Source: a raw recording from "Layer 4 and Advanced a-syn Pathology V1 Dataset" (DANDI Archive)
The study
Alpha-synuclein preformed fibrils, which seed Lewy-like aggregates, were injected into mouse primary visual cortex (V1), and neuronal calcium was imaged there in vivo: layer 4 at 3-6 months after injection, and other mice at a later stage.

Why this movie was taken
It is one of many recordings collected to follow V1 activity; this is a spontaneous run at 4 months in a live Scnn1a-Cre:GCaMP8s mouse. The file does not say whether this mouse got fibrils or was a control. Two-photon imaging of GCaMP8s, a calcium indicator mainly in layer 4 excitatory neurons; it brightens when they fire and does not label aggregates. Left: fluorescence, fixed contrast. Right: same field, dF/F above each pixel's 30th percentile in this clip, 0% (black) to +79% (white); fine speckle is noise, embossed edges are tissue motion. The clip is 150 frames over 59.6 s, about 0.4 s apart, each averaging 4 raw frames (10 per second), cut from raw frames 1793-2392 of 3000. Brief events are blurred by averaging. Frames were rigidly aligned and smoothed; bleaching was not corrected. No spatial scale; the view may be rotated or mirrored. The clip was not chosen for its content.

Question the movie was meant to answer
Without a stated stimulus, which cells, if any, change in brightness, when, and are the changes separate or shared?

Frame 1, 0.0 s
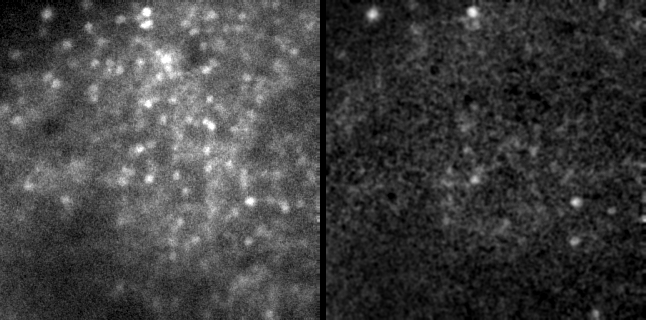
The system is a patch of mouse primary visual cortex made up mainly of layer 4 excitatory neurons, whose small cell bodies sit in a felt of dendrites and axons, the neuropil. Layer 4 is the main target of visual thalamic input, and its neurons also excite one another while local inhibitory cells, largely unlabelled here, hold them in check. When a neuron fires, calcium enters through voltage-gated channels and binds GCaMP8s. The indicator brightens quickly and fades more slowly, so bursts show better than single spikes, especially after averaging. Without a stated stimulus, firing would reflect ongoing thalamic and recurrent drive and the animal's arousal. The experiment asks whether cells fire separately or together, which seeded alpha-synuclein could alter; whether this mouse received fibrils is unknown.

At this moment somatic activity is sparse. Dozens of somata are visible by fluorescence, but that partly reflects indicator level and resting calcium. Only about half a dozen scattered somata stand clearly above their own baseline in dF/F, so these have probably fired recently. The neuropil, however, is modestly raised almost everywhere, by about a tenth over its baseline, so some shared dendritic and axonal activity may be under way while most cell bodies stay quiet. One frame cannot show whether the active cells rose together.

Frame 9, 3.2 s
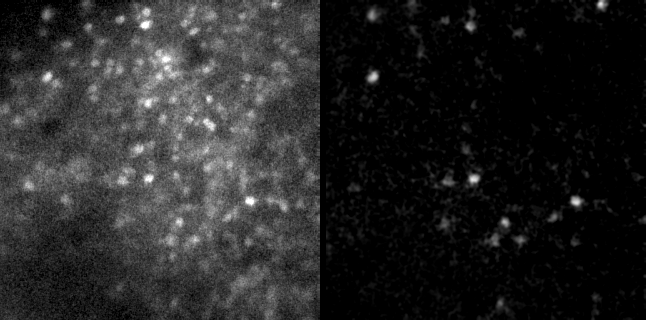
Individual layer 4 neurons are firing in a staggered sequence rather than as one population. By 1.2 s a neuron below the centre has brightened abruptly, along with the lower cell of the close pair near the top edge; each has lost about half its signal by 3.2 s. A neuron near the left edge jumps up by 2.4 s and is already dimmer by 3.2 s, the fast rise and slower fall expected when a brief burst loads GCaMP8s with calcium. Two neighbours of the below-centre neuron also rise by 2.4 s, so small groups may share input. The bright cell at lower right stays elevated throughout, probably through repeated firing.

Meanwhile the diffuse neuropil signal dips by 1.6 s, surges to its highest at 2.4 s just as those three cells jump, then collapses to its lowest at 3.2 s. The surge was probably shared synaptic and axonal activity that helped bring those cells to threshold. The pattern of resting somata is unchanged through the collapse, so a focus shift is an unlikely cause. Active somata stand out after it, as expected if their calcium clears more slowly than that of thin processes.

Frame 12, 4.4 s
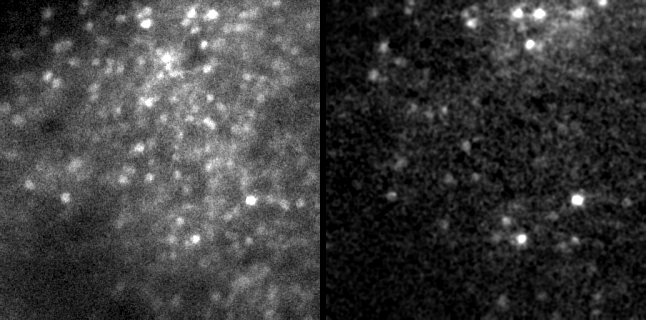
A local group of layer 4 neurons near the top edge has been recruited almost together, while the wider network also becomes more active. One of them rises by 4.0 s; its immediate neighbour and a third cell just below, both only faint at 4.0 s, jump within the next frame. The neuropil around them brightens too, extending beyond the somata, which suggests that dendrites and axons in this patch are loading with calcium. Shared thalamic or recurrent excitation probably drives this, though out-of-focus cells could add to the glow, and 0.4 s sampling cannot show who excites whom.

A weaker neuropil rise spreads across much of the field from 3.6 s, reversing the earlier dip. By 4.4 s it is about twice as large around the top group as elsewhere, so a widespread increase in drive was probably strongest there.

Elsewhere, firing stays individual: the lower-right neuron climbs higher and a cell below centre brightens by 4.0 s, while the central and left-edge neurons fade as calcium clears.

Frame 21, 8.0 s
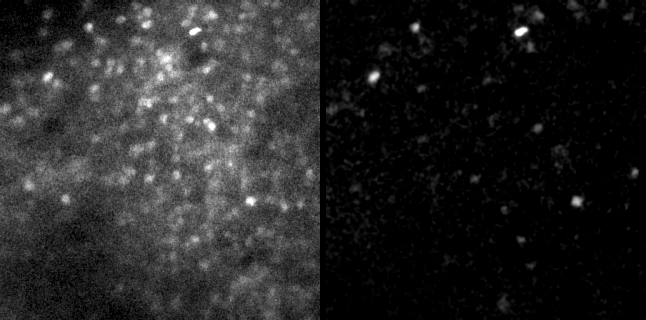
Recruitment moves from one local group of layer 4 neurons to another, which argues against a single population burst. The top group fades unevenly from about 5.6 s as calcium clears, and its surrounding glow is gone by 6.4 s, so that input was probably transient. At 6.8 s a second group toward the upper left lights up: one neuron jumps strongly, others nearby rise within the same frame or the next, and faint neuropil brightens around them. Shared input to that patch would explain this. The lower-right neuron declines from 6.4 s, as if its sustained firing is easing.

The neuropil across the field stays raised from 6.0 to 7.2 s, and the second group is recruited within that raised period; it then drops to its lowest level by 8.0 s, probably because synaptic and axonal activity ends. A neuron just below the fading top group begins to rise at 7.2 s, while the neuropil is still high, and is intensely bright from 7.6 to 8.0 s. Its firing therefore started during the shared activity, and its calcium, perhaps with further spikes, outlasted it.

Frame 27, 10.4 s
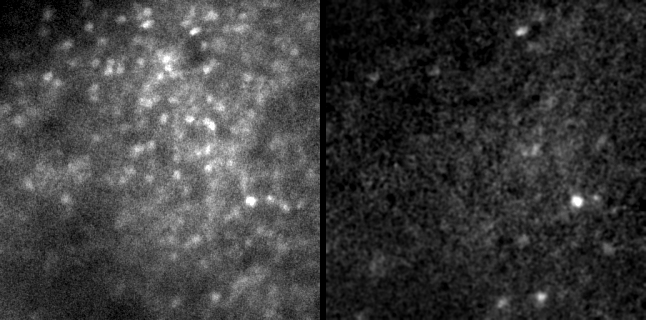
Layer 4 passes through a lull and then re-engages, with the renewed activity starting on one side of the field. From 8.0 to 9.2 s few new cells fire. The strongly driven top neuron and the upper-left neurons fade over a second or more, as expected when calcium clears after bursts. The neuropil stays low and is lowest at 9.2 s, so 8.0 s was not the bottom of the dip.

At 9.6 s the neuropil begins rising, first toward the right and lower right, then across most of the field by 10.0 to 10.4 s, leaving the upper left weakest. The lower-right neuron, declining until 9.2 s, climbs again with it, so its firing had paused or slowed rather than ended. A neighbour beside it, two cells near the bottom edge and a small pair right of centre also brighten. Rising shared thalamic or recurrent drive probably recruits these cells. The rise is uneven across the field and selective among cells while the resting somata keep their pattern, so a drift of focus is an unlikely explanation.

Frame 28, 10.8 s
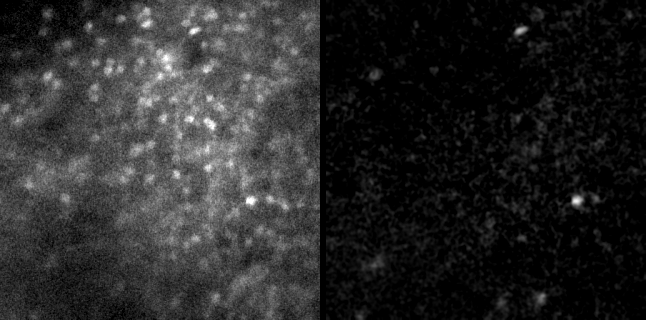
The shared rise across layer 4 ends abruptly: between 10.4 and 10.8 s, neuropil calcium signal drops by about a tenth over nearly the whole field, and the small pair right of centre and the two cells near the bottom edge dim with it. A brief synaptic volley that ended is the likeliest cause, because GCaMP8 gives a strong neuropil signal and calcium transients are especially rapid in thin axons and dendrites [PMC10060165]. The tissue hardly moves and the resting somata keep their pattern, which argues against a focus shift; a small uniform change in image brightness could still add to the fall.

The lower-right neuron and the strongly active top neuron also dim but remain far above their surroundings, so their somatic calcium is still high and reflects their own recent firing. A neuron toward the upper left stands out slightly more against the darker neuropil, too weakly to call a new burst. No new group is clearly recruited.

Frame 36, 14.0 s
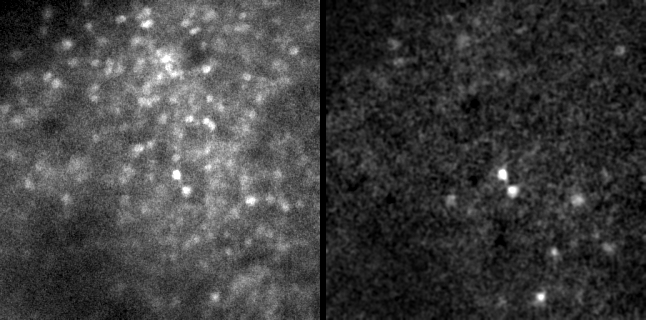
Two neighbouring layer 4 neurons just below the centre end a second lull by firing strongly, almost together. Until about 12.4 s little is recruited: neuropil calcium is lowest at 11.2 s, and the top neuron fades toward baseline as its calcium clears. Shared signal then flickers up at 12.8 s, slightly more on the right, drops out at 13.2 s, and covers most of the field by 13.6 s. Within this rise, the upper cell of the pair builds from 12.8 s, its partner is only faint at 13.6 s, and both jump by 14.0 s. Repeated spiking that grew into a burst would explain this, with common input a probable cause of their joint jump.

A neuron near the bottom edge also climbs from 12.8 s, whereas the lower-right neuron recovers briefly, then dims at 14.0 s. Somata and neuropil therefore do not simply share one signal. The shared rise more likely sets a favourable background: new firing begins as it builds, but only in a few cells.

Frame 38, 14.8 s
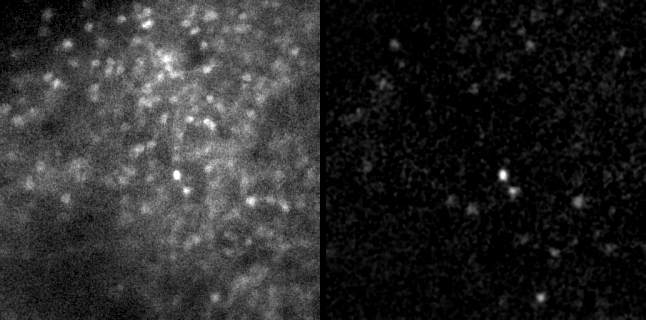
The paired neurons below the centre part ways, so their near-simultaneous recruitment did not commit them to the same firing pattern. Both stay bright at 14.4 s, but by 14.8 s the lower cell has dimmed sharply while the upper one remains intense. The lower cell probably fired a short burst and is clearing calcium, whereas the upper cell either kept spiking or loaded more calcium; its signal is near the display's ceiling, so a partial fall could be hidden.

Around them the shared signal collapses: neuropil calcium slips by 14.4 s, then drops across nearly the whole field by 14.8 s, much as at 10.8 s. The resting somata keep their pattern, so the end of a synaptic volley is more likely than a focus shift. The lost background accounts for only part of the dimming of the lower cell and of the bottom-edge neuron. A weak cell below and left of the pair nevertheless emerges at 14.4 s and persists, suggesting modest individual firing.

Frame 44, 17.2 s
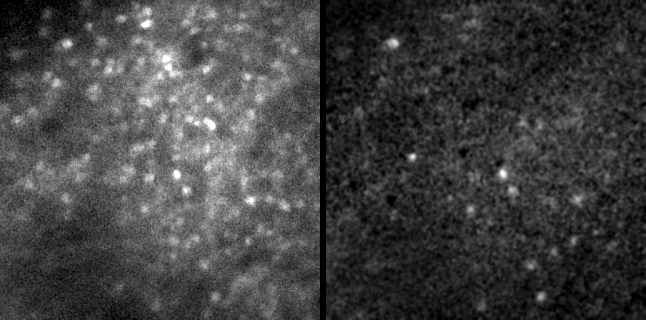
The upper neuron of the central pair keeps a high calcium load while its partner fades, so their activity remains separate after the joint start. The upper cell is intense through 16.0 s and only modestly smaller and dimmer by 17.2 s, which probably needs repeated spiking rather than one slowly clearing burst. Meanwhile the lower-right neuron and a few neighbours below it brighten by 15.6 to 16.0 s, then weaken, consistent with brief local recruitment.

Neuropil signal rises to 16.0 s, almost vanishes at 16.4 s, returns at 16.8 s and is highest at 17.2 s. The tissue does not shift at the 16.4 s collapse and the resting somata keep their pattern, so short volleys of synaptic activity are a better explanation than movement, with some uniform brightness change possible.

At 17.2 s, as the neuropil peaks, a neuron left of centre appears abruptly and an upper-left neuron brightens. Several other scattered cells, left of the central pair, above the centre and lower in the field, begin to rise faintly in the same sample. Common input could start them together. The field moves by only a small fraction of a soma, too little to make these jumps.

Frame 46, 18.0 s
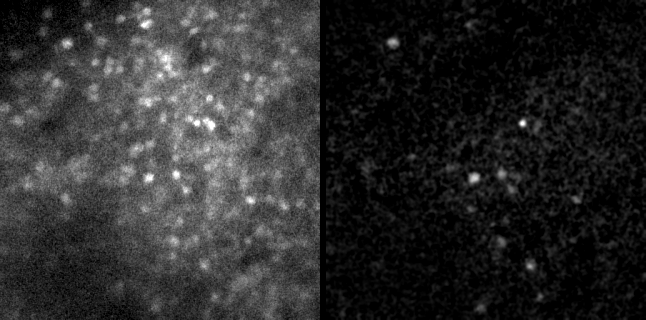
A set of scattered layer 4 neurons switches on together as the upper cell of the central pair finally quiets. That cell dims sharply by 17.6 s and again by 18.0 s, so its repeated spiking has probably stopped or slowed and calcium is clearing. In the same step, a neuron just to its left and another just above the centre, both faint at 17.2 s, jump and stay bright at 18.0 s, and three cells lower in the field rise with them. Five separated cells starting within about one sample, as neuropil calcium peaked, suggest common thalamic or recurrent input. Most cells between them stay quiet, so it reached a selected set.

Neuropil signal falls at 17.6 s and collapses by 18.0 s, leaving a weak residue on the right. Fading synaptic drive would do this; the newly active somata persist because their calcium clears more slowly or because they keep spiking.

The upper-left neuron also persists, supporting real firing at 17.2 s. The left-of-centre neuron falls by stages, to about a third by 18.0 s, as a brief calcium transient should, so its jump was probably short firing rather than tissue movement.

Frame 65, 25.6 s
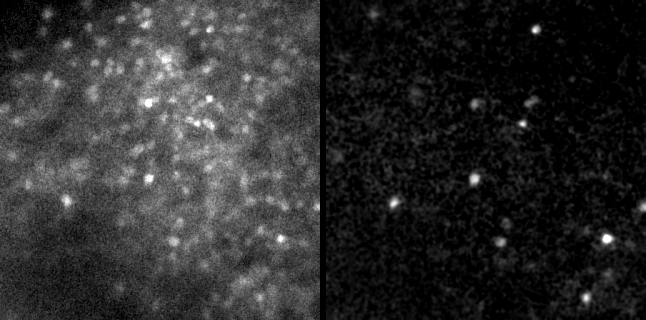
Layer 4 now combines a few persistently active neurons with a changing set of newly recruited ones. The neuron above the centre and the one left of the central pair stay elevated from 18.0 to 25.6 s, and one of the lower cells that switched on with them does too; the other two lower cells fade from about 23 s. Because GCaMP8s usually fades much sooner, the persistent cells probably keep spiking, although slow calcium clearance could contribute. The central pair and upper-left neuron meanwhile fade into the background.

Recruitment is otherwise staggered. After a lull at 19.2 s, neuropil signal rises by 20.4 s, most strongly on the right. By 21.6 s a cell above and left of the centre and a small cluster above the centre light up, then brighten further by 23.2 s, when a cell toward the left and a lower-right cell, not the one active before 18 s, also stand out. This could reflect rising shared drive reaching scattered neurons at different times.

Neuropil drops again by 24.4 s with many somata dimming together, as if shared drive eased. Yet the new lower-right cell stays intense, a neuron near the bottom strengthens by 25.6 s, and a top neuron appears abruptly at 25.2 s, supporting separate firing.

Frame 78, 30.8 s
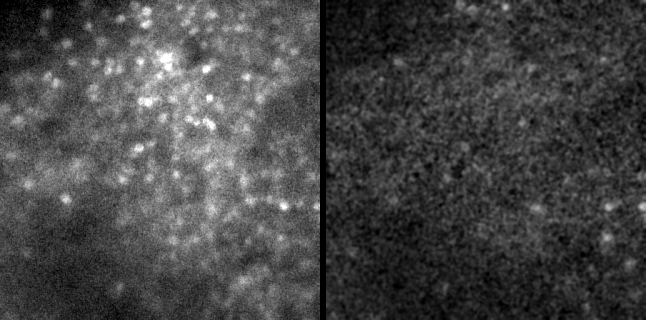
The persistently active layer 4 neurons stop together or nearly so, and the network enters a deep lull before shared signal returns without strong somatic firing. The neuron left of the central pair, the one above the centre, the left-side cell and the top cell all weaken from 25.6 s and are nearly gone by 28.0 to 29.2 s; the bottom cell fades too, and the lower-right neuron declines last. This fits spiking that ceased or slowed, with calcium then clearing over a few seconds. It also makes slow clearance alone an unlikely explanation for the earlier 7 s of elevation.

Neuropil calcium rises briefly at 28.4 s, when a cell at the top edge and one toward the right edge appear. It almost vanishes at 29.2 s, returns at 30.0 s and is strongest across most of the field by 30.8 s. Then only a few somata stand out, mainly the cell toward the right edge, the lower-right cell and a weak one below the centre. Synaptic drive below most cells' spike threshold could do this. The resting somata keep their pattern, so a focus shift is less likely, though a uniform brightness change could add to it.

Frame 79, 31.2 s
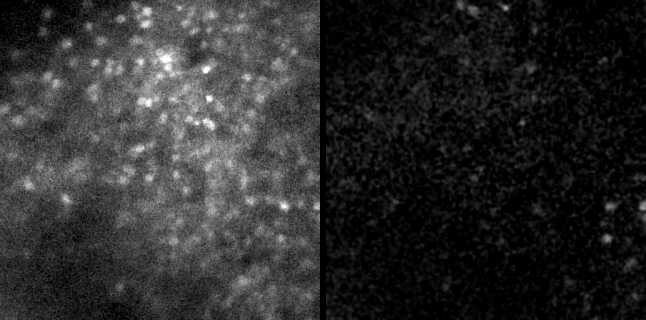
The shared signal that returned across layer 4 at 30.8 s lasts no longer than one more sample. Neuropil calcium collapses over nearly the whole field by 31.2 s, with only a faint residue toward the upper left and top. Weak synaptic drive that stopped would explain this, since thin processes clear calcium quickly. The tissue hardly moves in this step and the resting somata keep their pattern, so a focus shift is an unlikely cause, although a uniform brightness change could contribute. The uneven residue suggests that at least part of the signal was neuropil activity.

The right-edge neuron and two lower-right neighbours keep clear signal against the darkened neuropil, so their calcium load probably reflects their own recent spiking, and perhaps shared local input. The weak cell below the centre nearly disappears, so it may have fired little or not at all. No new neuron is convincingly recruited.

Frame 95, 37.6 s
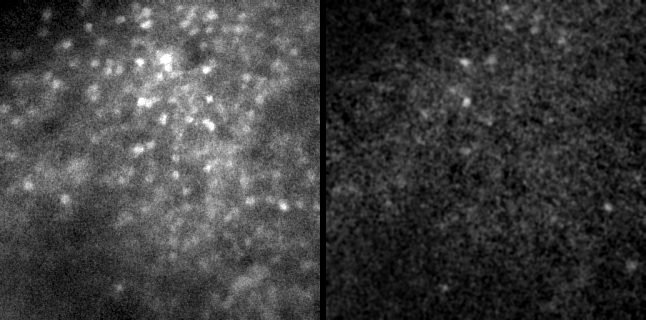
After about three quiet seconds, a local group of layer 4 neurons above the centre fires in a staggered burst, so recruitment again stays within a patch. The right-edge and lower-right cells active at 31.2 s fade by 33.2 s as calcium clears. At 34.4 s the patch shows only faint signal. By 35.6 s one neuron is clearly active, with a weaker cell below it and a diffuse streak beside a cell above. That streak is mostly gone by 36.4 s, so it may be a brief dendritic or axonal calcium rise. Meanwhile the upper cells jump at 36.0 s, as neuropil signal rises across the field; one nears the display's ceiling, and one of the two lower-right cells seen at 31.2 s fires again, perhaps by coincidence. Shared local input, with cells reaching threshold at different times, is the likely cause.

The neuropil is nearly dark by 37.2 s, while these somata still hold calcium. By 37.6 s the upper pair has dimmed sharply, their neighbour below less so, just as neuropil rises again across most of the field. A new shared rise therefore did not re-excite this group, which was probably already clearing calcium.

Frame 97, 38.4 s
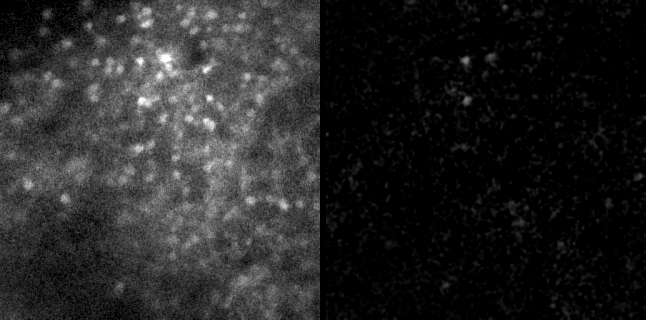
The burst above the centre is winding down as the shared signal across layer 4 disappears again, so no new group takes over. The neuropil rise of 37.6 s falls in two steps, partly by 38.0 s and almost entirely by 38.4 s. Ending synaptic drive would do this. The somata look fainter as the field darkens, but their pattern holds and the tissue hardly moves, so a focus shift is not needed to explain it.

The upper pair and the neuron below them remain distinct against the dark neuropil, losing roughly a third to a half of their signal, part of it the lost background. After the pair's sharp drop by 37.6 s, this slower tail fits residual calcium still being cleared, perhaps with occasional spikes. A diffuse glow beside the lower neuron at 38.0 s is nearly gone one frame later, too brief and weak to call local recruitment.

The lower-right neuron fades almost to background, so its latest firing was probably short. A right-edge cell brightens weakly at 38.0 s but does not hold.

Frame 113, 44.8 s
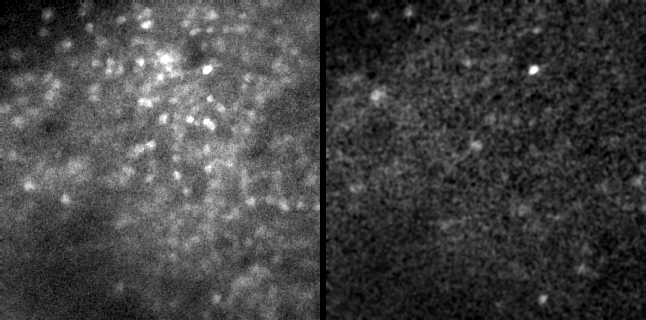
Activity in layer 4 passes from the patch above the centre to a neuron on its right, so single-cell firing again outlasts the shared signal. The cell below the upper pair jumps in a new burst by 39.6 s and peaks from about 40.0 to 40.8 s. At 40.0 s the neuropil around the patch brightens locally, about twice as much as in the lower half of the field, and other nearby cells rise with it, so local shared input is likely. The bursting cell then fades to background by 44.8 s, consistent with calcium clearing after spiking slows or stops, while the pair stays weak. A cell right of centre also rises by 39.6 s but fades sooner.

The neuron to the right is bright by 40.0 s and still intense at 44.8 s, probably through repeated spiking. Its signal survives two neuropil swings: up at 42.8 s, down over most of the field except the upper left at 43.6 s, then up again. A cell below the centre and a top cell fire only briefly meanwhile.

At 44.8 s, as neuropil signal peaks, a neuron near the bottom edge newly appears, as do weaker upper-left and central cells. Rising shared drive probably recruits them.

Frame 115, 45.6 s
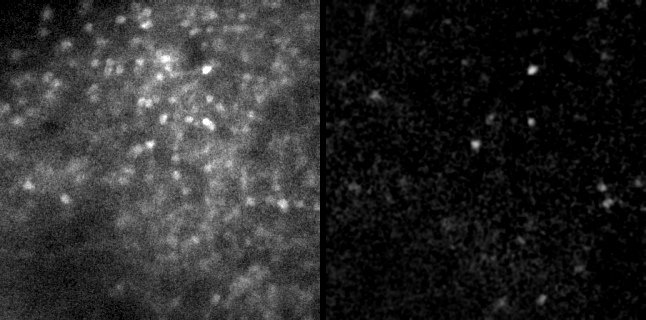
Several separated layer 4 neurons fire together just after the shared signal peaks, so their calcium rises while the neuropil is already falling. By 45.2 s the central cell that was weak at 44.8 s jumps, a neuron above and right of it appears, and two neighbours at lower right light up from near background. All rise within about one 0.4 s sample, so common thalamic or recurrent input, perhaps the same drive that raised the neuropil at 44.8 s, is likely; the cells between them stay quiet, so it reached only some neurons.

Neuropil calcium slips at 45.2 s, then nearly vanishes by 45.6 s, as fading synaptic drive would predict; it takes a little of the apparent signal from the lower-right and upper-left cells with it. The newly active somata nevertheless persist, as expected from calcium still being cleared. The long-active neuron to the right of the patch above the centre loses about a third of its signal but stays among the brightest, so its spiking has probably slowed rather than stopped.

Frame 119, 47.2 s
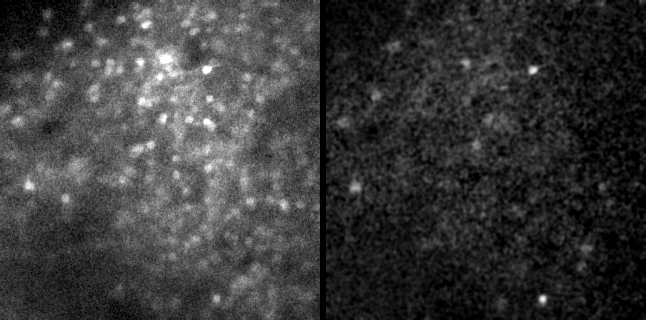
The neurons recruited together at 45.2 s clear their calcium while others fire on their own schedules, so the joint rise does not become a sustained network event. The central cell and the one above and right of it fade over about a second; the latter is essentially gone by 46.8 s, and the lower-right neighbours also weaken. The long-active neuron sinks to a low from 46.0 to 46.8 s, then rebounds sharply by 47.2 s, probably a pause or slowing of spiking followed by a new burst.

A neuron near the left edge brightens by 46.0 s, just as neuropil calcium reaches its minimum, and the bottom-edge neuron builds from 46.4 s to its brightest at 47.2 s. Their firing therefore does not depend on a high shared signal.

Neuropil then recovers, most clearly in the upper and central field by 47.2 s and least on the right, with a weak soma above the centre and a diffuse central glow. This uneven return fits synaptic drive that is stronger in some patches than in others.

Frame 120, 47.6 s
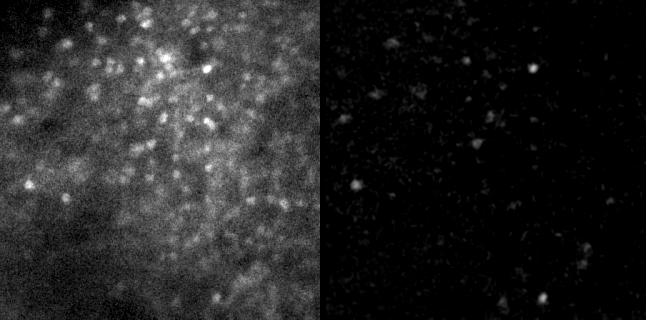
The shared recovery across layer 4 does not hold: neuropil calcium collapses over nearly the whole field within one sample, while the main active neurons keep their calcium. A short synaptic volley that ended is the likeliest cause. The somata do shift slightly together in the raw fluorescence, but by less than a tenth of a cell body, and their pattern is otherwise unchanged; so small a movement would not darken the whole field. A uniform brightness change could contribute. The diffuse central glow largely vanishes with it, leaving only a weak soma and faint traces.

The long-active neuron loses little more than its background does, so it has held its calcium and may still be spiking. The bottom-edge and left-edge neurons each lose a further part of their signal but stay well above background, as expected from calcium still clearing after their recent bursts. A weak cell near the centre persists, so calcium in these cells is not simply following the neuropil. Other faint somata look more distinct against the dark background, but none clearly starts a burst.

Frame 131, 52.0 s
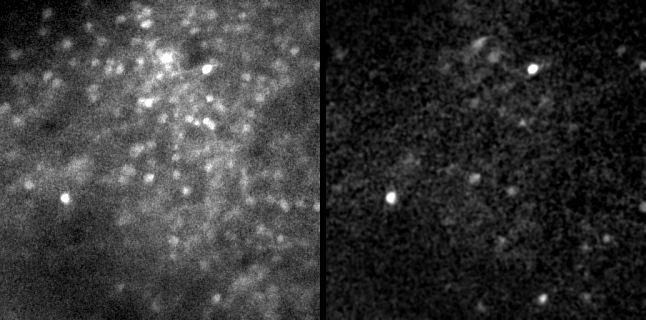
A neuron beside the fading left-edge cell begins firing strongly in layer 4, while the long-active neuron right of the upper patch restarts. The left-edge cell weakens unevenly and is nearly gone by 50.8 s, as expected when calcium clears. Its neighbour stays near baseline until then, jumps by 51.2 s and approaches the display's ceiling at 52.0 s, so even close cells fire on separate schedules. The long-active neuron dips at 48.0 s and again at 49.6 s, then climbs to 52.0 s, again suggesting paused or slowed spiking followed by bursts.

Two weaker cells below the centre appear by 50.4 s and persist, probably from modest firing. One is the neuron left of the central pair, and near 50.0 s it rises together with the cell above the centre and one near the bottom, its partners at 17.2 to 17.6 s. Part of the same set is therefore recruited again. Another cell further up is clear only at 51.2 s.

Neuropil signal swings up and down repeatedly, nearly vanishing at 50.8 to 51.2 s just as the new neuron jumps, so that jump is not shared background. At 52.0 s the patch above the centre glows locally, with a streak and a weak soma, probably local dendritic or axonal calcium.

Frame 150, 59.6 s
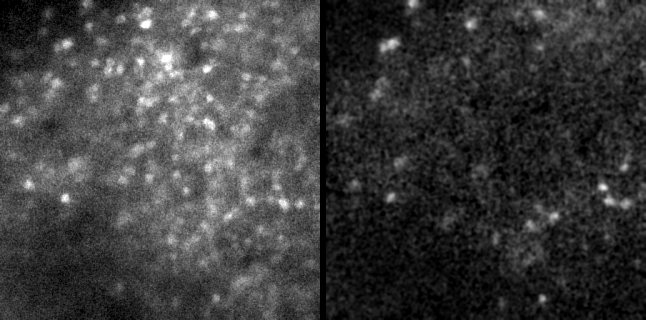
Layer 4 hands activity to new local groups as its longest-active neuron falls silent. That neuron, right of the upper patch, stays intense to 54.4 s, weakens from 56.0 s and is nearly lost by 59.6 s, so its spiking probably slowed or stopped and calcium cleared. The cell beside the left edge dims by 53.2 s, re-brightens at 56.0 s and fades again, suggesting separate bursts, while its left-edge neighbour rises only at 58.0 to 58.4 s. Earlier cells also return: the lower-right neuron that was intense at 25.6 s is active from about 53 to 58 s, and the neuron left of the central pair bursts at 56.4 s.

Recruitment then shifts across the field. A cell of the close pair near the top edge fires at 57.6 s amid raised upper neuropil, two lower-right neurons appear at 58.0 s with a diffuse glow below them, and a right-edge cluster lights up by 58.8 to 59.2 s, with a second upper-left cell at 59.6 s. Local shared input is likely in each patch.

The streak above the centre is nearly gone by 53.2 s, so its origin stays uncertain. Across the clip, firing is mostly individual or in small groups, though new firing tends to begin when the neuropil signal is high. A shared population rhythm is not established, and fibril effects cannot be judged.

